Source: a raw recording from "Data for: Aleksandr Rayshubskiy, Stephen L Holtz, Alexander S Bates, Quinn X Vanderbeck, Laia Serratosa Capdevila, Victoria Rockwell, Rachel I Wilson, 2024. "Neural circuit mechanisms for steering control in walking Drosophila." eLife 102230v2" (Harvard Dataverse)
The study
The paper concerns steering control in walking Drosophila. This part of the deposit holds 177 two-photon trials of the central complex, from four experimental and four control flies. File names suggest GCaMP6f in E-PG compass neurons, with puffs (presumably ATP) meant to activate P-EN1 neurons through the P2X2 channel.

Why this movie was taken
It is one trial, not selected for its content, from control fly 04, inferred to carry P2X2 without a P-EN1 driver and to be tethered on a ball. Top: green is channel 1 (inferred GCaMP6f, brighter when calcium rises); magenta is the red detector, source unknown. Bottom: green dF/F of the same field, black-red-yellow-white for 0 to 1.0, relative to each pixel's 20th percentile. 250 frames, 0.242 s each, cover 0 to 60.5 s. Inferred puffs: 4.4, 9.5, 16.3, 23.0, 29.8, 33.9, 40.1, 43.3, 46.6, 50.2, 53.4, 56.7, 60.1 s. Each frame averages 3 volumes of 16 planes, so depths overlap; it is spatially smoothed, without motion correction, so brain movement can change dF/F. In dim recordings scattered dF/F mottling is mostly noise. Neuropil, orientation and scale are not given; walking is not shown.

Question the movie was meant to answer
Does the green signal change in place or strength during the trial, and does any change relate to the puff times?

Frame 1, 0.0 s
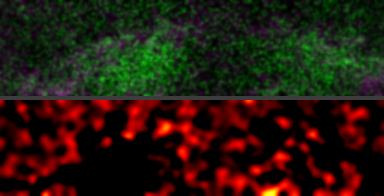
The cells are E-PG neurons, if the inferred GCaMP6f label is right. In other work, each E-PG collects input in one wedge of the ring-shaped ellipsoid body and sends output to the protocerebral bridge and gall; heading is held as a single calcium bump in the ellipsoid body, and P-EN neurons, driven by E-PGs and turning signals, feed back with an offset that pushes the bump around as the fly turns (PMC5440168). ATP puffs onto P2X2-bearing P-EN1s should force such a shift. This control fly probably lacks P2X2 in P-EN1s, so the puffs test for effects of ATP, pressure or movement, against bump shifts the fly makes itself.

Before the first puff, GCaMP6f is concentrated in two broad patches of neuropil either side of a dark gap, with thin tracts leaving both outer sides. These are most likely the two sides of the ellipsoid body, part of the ring lying beyond the field: in another trial of this fly, one bump sits on one side for half a minute and then swings along the lower arc to the other. There the brighter side follows the bump, so the brighter patch here probably holds it too. Much of that patch is dark in dF/F, but the scale is relative to each place's own low level: dark means weaker than usual, not silent. The strongest dF/F spot, below the dimmer patch, cannot be told from noise in one frame.

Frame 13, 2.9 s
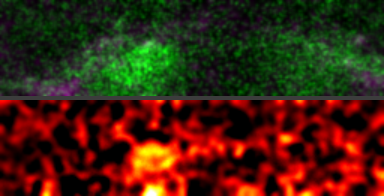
Calcium in the brighter patch's E-PG processes flickers up and down several times before any inferred puff, strongest on the side nearer the gap. That side brightens at 1.5 s, and the whole patch then sinks by 2.2 s to its lowest level so far. It rises again at 2.4 s, nearly vanishes at 2.7 s, and by 2.9 s a compact gap-side region reaches roughly 0.6-0.8 dF/F, with raw GCaMP6f brighter in the same place. Processes on the patch's outer side stay low throughout, so the patch is not brightening equally.

Recurrent E-PG drive as the fly moves or turns could produce this without ATP, since bump strength as well as position depends on turning in other work (PMC5440168), but walking is not shown. The red landmarks barely move, so a sideways shift does not explain it, although movement in depth cannot be excluded for such quick reversals. The dimmer patch stays flat, as expected if a single bump lies on the other side of the ring. The earlier edge spot below it did not persist and was probably noise.

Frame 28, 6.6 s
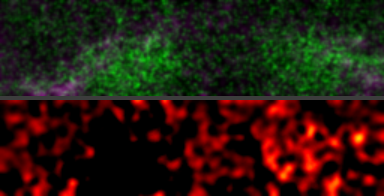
The calcium rise in the brighter patch's E-PG processes ends before the first inferred puff, so ATP did not cause the fall. Its dF/F drops to scattered mottling by 3.4 s, returns weakly and patchily at 3.6-3.9 s, and is mostly below reference by 4.1 s. GCaMP6f can decay nearly this fast once E-PG firing eases, or the bump may slip toward ring processes outside the field; a shift in depth is also possible.

The puff at 4.4 s brings no clear response: the patch is still low at 4.9 and 5.3 s. A weak rise, first on the gap side and then spread over the patch, lasts from 5.8 to 6.3 s and is gone by 6.6 s. It begins more than a second late and is no stronger than the activity before the puff. In an experimental fly with P2X2 in P-EN1, by contrast, E-PG calcium rises severalfold within about a second of each puff.

The dimmer patch looks slightly more mottled at 6.3-6.6 s, but within its usual noise, so there is no evidence that activity has moved to that side.

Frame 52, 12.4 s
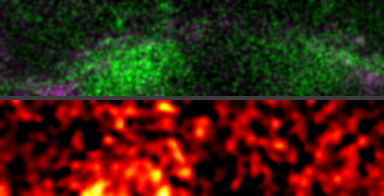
E-PG processes in the brighter patch become active again in short bouts, and the active place changes within about 2 s. They stay mostly below reference through 7.5 s, recover weakly at 8.0-8.3 s, are dark again at 8.5 s and return weakly around 9.0-9.2 s. At 10.2-10.4 s a compact gap-side region reaches roughly 0.7-1.0 dF/F, with raw GCaMP6f brighter there too. It is gone by 10.7 s, and the core is below reference at 11.2 s. The gap side lights up again at 11.4 s, and by 12.4 s activity has spread across the lower patch and to its lower outer edge.

The first gap-side bout follows the 9.5 s puff within a second, but weak recovery had begun earlier, a similar bout occurred before any puff, and the first puff evoked nothing similar, so chance timing is plausible. A bump carried by the fly's own turning could move like this from the gap side outward. Red-channel landmarks stay roughly in place, arguging against a sideways brain shift but not a depth change. The dimmer patch stays flat, as a single bump on one side of the ring would predict.

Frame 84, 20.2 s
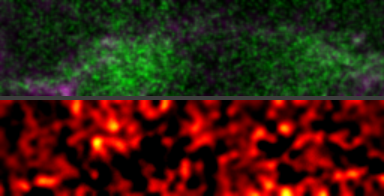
Calcium in the brighter patch's E-PG processes rises strongly near 14 s, then repeatedly falls and returns without following the puffs. Their dF/F is already low at 12.6 s and the gap side is darkest at 13.6 s. From 13.9 s it climbs across core, gap side and lower outer part, peaking at 14.3-14.8 s, with the thin tract leaving the outer side brightening too. It weakens at 15.8 s, recovers at 16.0-16.5 s and is low again by 17.3-17.7 s. The gap side is strongest at 18.2-18.5 s and the lower outer part at 19.0 s, core and lower part rise together at 19.7 s, and the patch is largely back to its low level by 20.2 s. Raw GCaMP6f brightens and dims with it.

The 14 s rise comes over 4 s after one puff and 2 s before the next, and the falls occur both with and without a puff. This weakens the case for an ATP effect at 9.5 s.

The switch from gap side to lower outer part between 18.5 and 19.0 s could be the bump sliding along its side of the ring. The dimmer patch does not change with these highs and lows, so activity is not exchanged with it. The tissue shifts slightly upward near 19.7 s, which probably adds to the rim signal there, but too little to explain the changes in the core.

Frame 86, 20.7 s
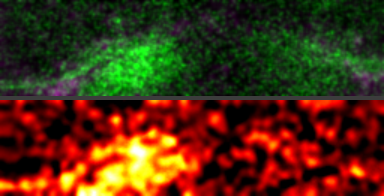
Calcium surges across most of the brighter patch's E-PG processes. Their dF/F climbs from near reference to roughly 0.5-0.8 within one frame, then to about 0.7-1.0 by 20.7 s, as raw GCaMP6f brightens by about 60% in the core. The last inferred puff was over 4 s earlier and the next is still to come, so ATP is an unlikely trigger; this is clear evidence that large rises occur without a puff.

GCaMP6f can rise this quickly when E-PGs begin firing, perhaps as the bump strengthens or moves back into these wedges with the fly's own turn. The core and lower part rise almost together, with the gap side slightly behind, so no clear travel is seen. The thin strand leaving the patch's outer side brightens as well; it is probably the tract in which E-PG axons run toward the gall, and it lit up with the bump in another trial of this fly. The red landmarks shift too little for sideways movement to cause the surge, though a depth change cannot be excluded. The dimmer patch stays flat, as expected if the ring holds one bump.

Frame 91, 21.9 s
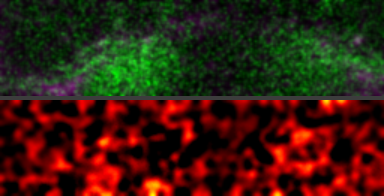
The surge in the brighter patch's E-PG processes lasts less than a second more, then ends without a puff. Their dF/F stays broadly at about 0.6-1.0 through 21.4 s, while its strongest spot jumps around without a consistent direction, so no travelling bump is evident. Core signal then halves by 21.6 s and is down to mottling by 21.9 s, with raw GCaMP6f dimmer; only the lower part stays modestly raised. The next puff is not until 23.0 s.

The fall fits E-PG firing easing off: it halves or better in each quarter second, about the pace of GCaMP6f itself, whose decay half-time is near 0.3 s in mammalian dendrites (PMC5138832). The strand on the outer side dims with the patch, as axons of the same cells would. The red landmarks and the dimmer patch stay within their usual noise, so nothing here requires a brain shift, although a change in depth would be hard to see.

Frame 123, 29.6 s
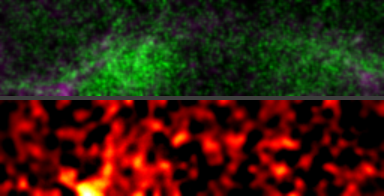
Activity in the brighter patch's E-PG processes changes place several times and also surges broadly once. Before the 23.0 s puff, the lower outer part is strongly active at 22.1-22.6 s while the gap side falls below reference. After weak signal around the puff, the gap side takes over at 24.8-25.5 s. At 27.0 s the lower outer edge is strong and the gap side is dark; at 27.5 s the whole patch surges to about 0.6-1.0 dF/F, along with the vertical stalk above it, and the signal narrows to the gap side by 28.2 s. From 28.4 to 29.6 s the lower outer edge is again strongest, with the gap side modest or weak.

One part falling as another rises fits a bump carried back and forth along one side of the ring, probably by the fly's own turning. The tissue moves slightly downward at 27.2-27.5 s, which may alter the field edge then, but it is back in place by 29 s while the lower outer edge stays strong. The broad surge comes over 4 s after the puff and before the next at 29.8 s, so ATP is a poor explanation. The dimmer patch stays flat.

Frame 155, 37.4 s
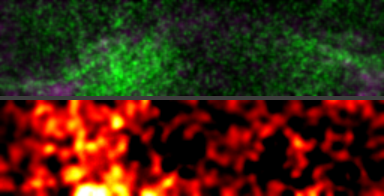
Calcium in the brighter patch's E-PG processes keeps rising and falling, then moves decisively to the lower outer side. By 30.1 s the patch is low; the gap-side core reaches about 0.6-0.7 dF/F at 30.9-31.1 s. After patchy phases and a deep low at 35.0-35.2 s, signal spreads broadly at 35.5-36.4 s. From 36.7 s the lower outer side takes over, and at 36.9-37.4 s it is at 0.6 to the top of the scale while the gap side is near or below reference.

This outward switch, held for several frames, is the clearest candidate yet for a bump moving along one side of the ring. The red landmarks hardly shift, so sideways movement does not explain it. dF/F also rises in the dim tissue above and outside the patch at 37.2-37.4 s. Out-of-focus light or E-PG neurites leaving the ring could do this, since that surround also brightens with a strong bump in another trial of this fly, but a tilt in depth remains possible.

The core is raised about 1 s after the 29.8 s puff but low at the same delay after 33.9 s, so no consistent ATP response appears. The dimmer patch stays flat.

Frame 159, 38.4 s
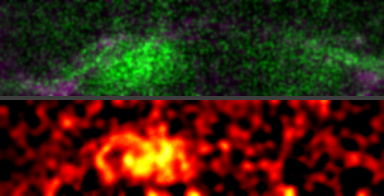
Signal in the brighter patch's E-PG processes returns from the lower outer side to the core and gap side within a second, as a bump moving back along the ring could do. The lower outer part weakens at 37.7-37.9 s but stays moderately raised, core, gap side and lower outer part are all active at 38.2 s, and by 38.4 s the gap side and core reach 0.7-0.9 dF/F while the lower outer part is low. Raw GCaMP6f follows the same order. The total is weak midway, so the bump may dim as it moves, or E-PG firing may ease and restart in neighbouring processes.

The dim tissue above and outside the patch loses its raised dF/F at 37.9 s. A tilt that reverses could add to this, but the red landmarks show almost no sideways shift, and the signal is now confined to neuropil.

The last puff was over 4 s earlier and the next is at 40.1 s, so ATP is an unlikely cause. The dimmer patch does not change.

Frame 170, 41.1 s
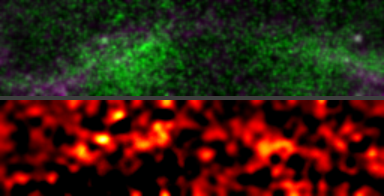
Calcium in the brighter patch's E-PG processes comes and goes about once a second here, and the brain then shifts. The core's dF/F weakens at 38.6-38.9 s, returns to roughly 0.6-1.0 at 39.1-39.6 s, and is mottled by 39.9 s, all before the 40.1 s puff. At 40.6 s the gap side and core reach about 0.5-0.9, but by 41.1 s the core and lower part are mostly below reference.

That brief rise follows the puff by half a second, yet the pre-puff rise was as large, so an ATP effect is not supported.

At 41.1 s the upper rim turns positive while the core darkens. Here the red landmarks move upward together, so tissue has shifted and bright neuropil now covers normally dim pixels along the rim. Small spots bright in both channels stand out along the upper edges of both patches at the same time. The core's loss is too large for that shift and is probably a real fall in calcium or a change in depth. The dimmer patch's mottling stays within its noise, so it gives no evidence for a bump transferring across the ring.

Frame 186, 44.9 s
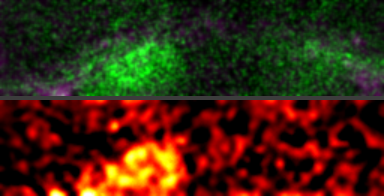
Calcium in the brighter patch's E-PG processes falls to one of its deepest lows, stays weak for over two seconds, then rises strongly. At 41.3 s a bright band still runs along the upper rim and gap-side core, continuous with the outer strand, while the tissue remains displaced upward, so movement contributes to that band. It fades by 41.6 s, and from 41.8 to 42.3 s the whole patch is below reference. Apart from brief signal in the lower part at 42.8 s, it stays low past 43.7 s. Patchy signal returns at 44.2-44.7 s, and at 44.9 s the core, gap side and lower part reach about 0.7-1.0 dF/F together, with raw GCaMP6f clearly brighter.

The rise ends sharply at the gap and the tissue above stays mottled, which favours renewed E-PG firing over a general brightening. The red landmarks shift only slightly.

The surge comes about 1.6 s after the 43.3 s puff. Equally large rises occurred without puffs, and other puffs evoked none, so this timing alone does not show an ATP effect. The dimmer patch stays flat.

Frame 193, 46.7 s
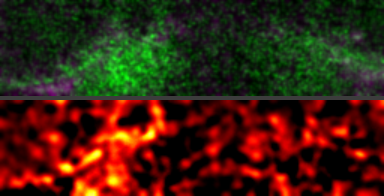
The strong calcium signal in the brighter patch's E-PG processes weakens, and then the brain shifts. Core dF/F falls from about 0.7-1.0 to roughly 0.5-0.6 by 45.2 s, then stays patchy, strongest in the core and gap side, through 45.7 s. This partial decay could be E-PG firing easing off.

By 46.2 s dF/F instead peaks at about 0.8-1.0 in a narrow arc along the upper rim, continuous with the strand leaving the outer side, while raw GCaMP6f in the core is not brighter. A dark band flanks the strand below, and a thin streak appears on the dimmer patch's upper edge at 46.4 s. The red landmarks move upward at 46.2-46.4 s, the largest shift so far, so bright tissue has moved over normally dim pixels. This accounts for about half of the rim rise; calcium in E-PG neurites along the rim may supply the rest, as the rim also lights up with a strong bump in another trial of this fly.

By 46.7 s the arc has thinned and the gap side is largely below reference. The arc precedes the 46.6 s puff, so ATP did not start it; any response to that puff cannot yet be judged.

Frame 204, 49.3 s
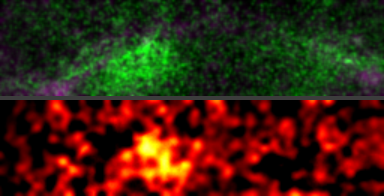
Calcium rises again in the brighter patch's E-PG processes, then becomes concentrated on the gap side. The rim arc breaks up by 47.1 s as the lower outer part holds some signal, and the patch is low at 47.4 s. Core signal returns at 47.6 s, and by 47.9-48.4 s dF/F is about 0.6-0.9 from the lower outer edge to the gap side. The lower outer part falls abruptly at 48.6 s, while the gap side stays raised and forms a compact region of about 0.8-1.0 at 49.3 s, where raw GCaMP6f is also brighter.

Because the gap side stays active as the outer part fades, this fits a bump shifting or narrowing along one side of the ring. The red landmarks stay in place through this switch, so sideways movement is not the cause.

The broad rise comes about 1.0-1.3 s after the 46.6 s puff, comparable to the surge after 43.3 s. Two similar delays deserve notice, but other puffs and puff-free rises still argue against a consistent ATP response. The dimmer patch stays flat.

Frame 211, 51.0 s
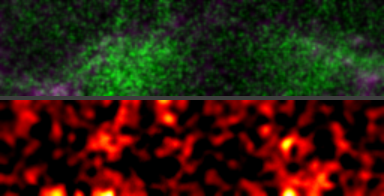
The compact gap-side signal in the brighter patch's E-PG processes ends before the 50.2 s puff, and activity passes briefly to the lower outer part. The gap side holds at about 0.8-1.0 dF/F through 49.6 s, then drops to mottling by 49.8 s, while the lower outer edge is raised by 50.1 s. The red landmarks do not move, so a bump sliding outward along the ring is plausible. The gap-side loss within one frame is faster than GCaMP6f decay usually allows, so a small change in depth may add to it.

A weaker return in the gap-side and lower parts, roughly 0.5-0.8 at 50.3-50.5 s, starts with the puff and is gone from the gap side by 50.8 s, too brief to count as a clear response. By 51.0 s the core and gap side are near reference and only mottling remains along the upper outer rim and lower edge. The dimmer patch looks slightly raised for this one frame, which is within its noise and does not show activity moving across the ring. Whether this puff is followed by a rise after a second or more, as after the previous two, cannot be judged yet.

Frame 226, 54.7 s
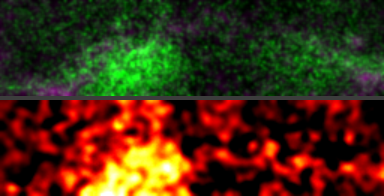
Calcium surges twice in the brighter patch's E-PG processes, each time more than a second after a puff. At 51.5 s the core and gap side are only patchy, but at 51.8 s, about 1.6 s after the 50.2 s puff, the core, gap side and lower part flash to about 0.8-1.0 dF/F or above. The flash is brief: the gap side is weak by 52.0 s and the patch mottled by 52.2 s. The gap side rises again at 52.7 s without a new puff.

At 53.0 s a band lights up along the upper rim and outer strand while the red landmarks shift upward, as with the arc at 46.2 s. It precedes the 53.4 s puff and is at least partly tissue movement. The core is low at 53.5 s, recovers from 53.9 s, and by 54.7 s the core, gap side and lower part reach about 0.8-1.0, with raw GCaMP6f clearly brighter.

The sharp edge at the gap favours E-PG firing. The tissue moves slightly downward at 54.7 s, too little to explain the rise in the core. Each of the last four puffs now precedes a strong rise by about 1-1.7 s, but such rises are frequent by this stage, so coincidence stays plausible. If there is a link, ATP, pressure or a startled turn could act without P2X2. The dimmer patch stays flat.

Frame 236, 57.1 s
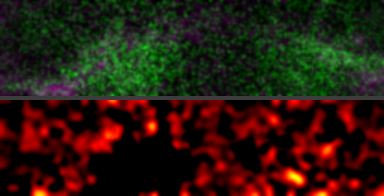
The high calcium in the brighter patch's E-PG processes peaks, then declines steadily and finally drops. Core, gap side and lower part peak together at 55.4 s, at 0.8-1.0 dF/F or above, the strongest level of the trial so far, with the stalk and outer strand bright as well. They stay high at 55.9 s with no consistent travel, so this looks like a bout of stronger firing rather than a moving bump. dF/F then falls smoothly to about 0.4-0.6 by 56.4 s, with some left on the gap side at 56.6 s and mottling at 56.9 s. Easing E-PG firing and GCaMP6f decay explain this phase, most of which precedes the 56.7 s puff.

At 57.1 s the whole core and gap side drop below reference in one frame. The dimmer patch does not rise, so activity has not passed across the ring. The red landmarks shift a little sideways, too little to darken the core, though a depth change could. The puff came a fraction of a second before and its pressure could have jolted the tissue, but the same deep low has appeared without puffs, and a later rise cannot yet be judged.

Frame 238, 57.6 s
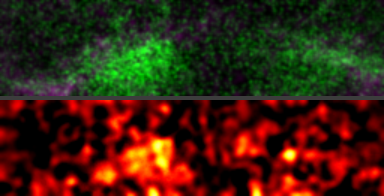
Calcium in the brighter patch's E-PG processes returns within half a second of the 57.1 s low. The gap side recovers first, to about 0.4-0.6 dF/F at 57.3 s while the core is barely above reference. By 57.6 s the core and gap side reach roughly 0.7-1.0, with a sharp edge at the gap and clearly brighter raw GCaMP6f. This order, from the gap side into the core, suits renewed E-PG firing or a bump moving back into these wedges; a brief movement in depth that reverses could also restore the signal. The lower outer part stays low. The red landmarks shift slightly and the dimmer patch does not change, so nothing points to exchange across the ring. The dimmer patch's lower spot does not persist and was probably noise.

The rise comes about 0.6-0.9 s after the 56.7 s puff, another close timing. However, these processes were already active until just before that puff, so this may be an interrupted bout resuming rather than a new response to ATP or pressure.

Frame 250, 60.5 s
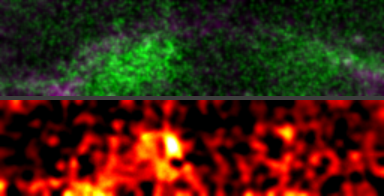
The brighter patch's E-PG processes do not hold the return seen at 57.6 s but go on switching in strength and place. Their dF/F is patchy by 58.1 s, about 1.4 s after the puff, when the rises after the previous four puffs were strong or beginning. Modest signal lies in the lower outer part at 58.3-58.6 s while the gap side is weak; then a compact gap-side and core region flashes to about 0.8-1.0 at 58.8 s. It fades at 59.0 s and is gone by 59.3 s. The red landmarks hardly move during this switch, so a bump shifting along one side of the ring is plausible.

At 60.5 s calcium rises once more, to about 0.7-1.0 on the gap side and also along the lower outer edge, with raw GCaMP6f brighter too. This comes some 0.4 s after the 60.1 s puff, but the trial ends, so its duration is unknown.

Across the trial, the signal changes repeatedly in strength and sometimes in place, always within the brighter patch. Several late rises follow puffs, but variable delays, failures and equally large puff-free rises show no consistent ATP response. Without walking data, self-driven changes of the bump cannot be confirmed, and movement in depth cannot be excluded.

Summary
E-PG neurons, if the inferred label is right, hold heading as one calcium bump in the ellipsoid body; P-EN feedback moves it as the fly turns (PMC5440168). The two patches are most likely two sides of that ring, partly outside the field: in another trial of this fly a single bump swings from one side to the other along the lower arc. Here the bump probably stays on the brighter side throughout, and dF/F shows its strength and small shifts. Calcium flickered near 2.9 s and 10-12 s, rose strongly at 14.3 s and stayed higher on average afterwards, with surges at 20.7-21.4, 27.5, 38-39.6, 44.9, 48, 51.8, 54.7-55.9 and 58.8 s. Between them the core fell to its low level, deepest at 2.2, 42.0 and 57.1 s. The active place moved between the lower outer edge (22.1-22.6, 28.4-29.6, 36.9-37.4 s) and the gap side (25, 38.4, 49.3 s). The dimmer side stayed flat. The brain clearly shifted at 41.1-41.6, 46.2-46.7 and 53.0 s, brightening the upper rim, but sideways shifts are too small to explain changes in the core. Depth movement and walking are not shown.

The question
The movie answers this partly. The signal clearly changes in strength: raw GCaMP6f in the core rises about 60% within half a second by 20.7 s. It also changes in place, from the lower outer edge at 37.4 s to the gap side at 38.4 s with little sideways movement, as a bump moving along one side could do. No consistent puff-evoked rise appears: averaged over the puffs, signal is no higher afterwards and is slightly lower in the first second, a fall that begins before the puff in the core. The surges at 14.3, 20.7, 27.5 and 38.4 s came over 4 s after a puff. Strong rises did follow the puffs at 43.3, 46.6, 50.2 and 53.4 s by about 1-1.7 s, but a comparable rise follows roughly 60% of random moments that late, and the next puff was not followed so. In an experimental fly with P2X2 in P-EN1, E-PG calcium rose by about 2 to 4 dF/F within about a second of each puff.

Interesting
1. The bump seems to stay on one side of the ring for a minute while its strength varies several times a minute. In other work bump strength depends on turning (PMC5440168), so stop-and-go walking could cause this. I am fairly confident of the side, not of the cause; ball-tracking records would test it.

2. Signal handed over between the lower outer edge and gap side (22-25, 37-38.4, 48-49.3 s) while landmarks stayed nearly still. Small bump shifts are likely, but the ring leaves the field just there. Separating the 16 planes and including the whole ring would decide.

3. Large rises became more frequent after about 14 s. Arousal, walking, or a slow effect of puffing without P2X2 could raise bump strength. I am unsure; puff-aligned averages across the control trials, and saline puffs, would test it.

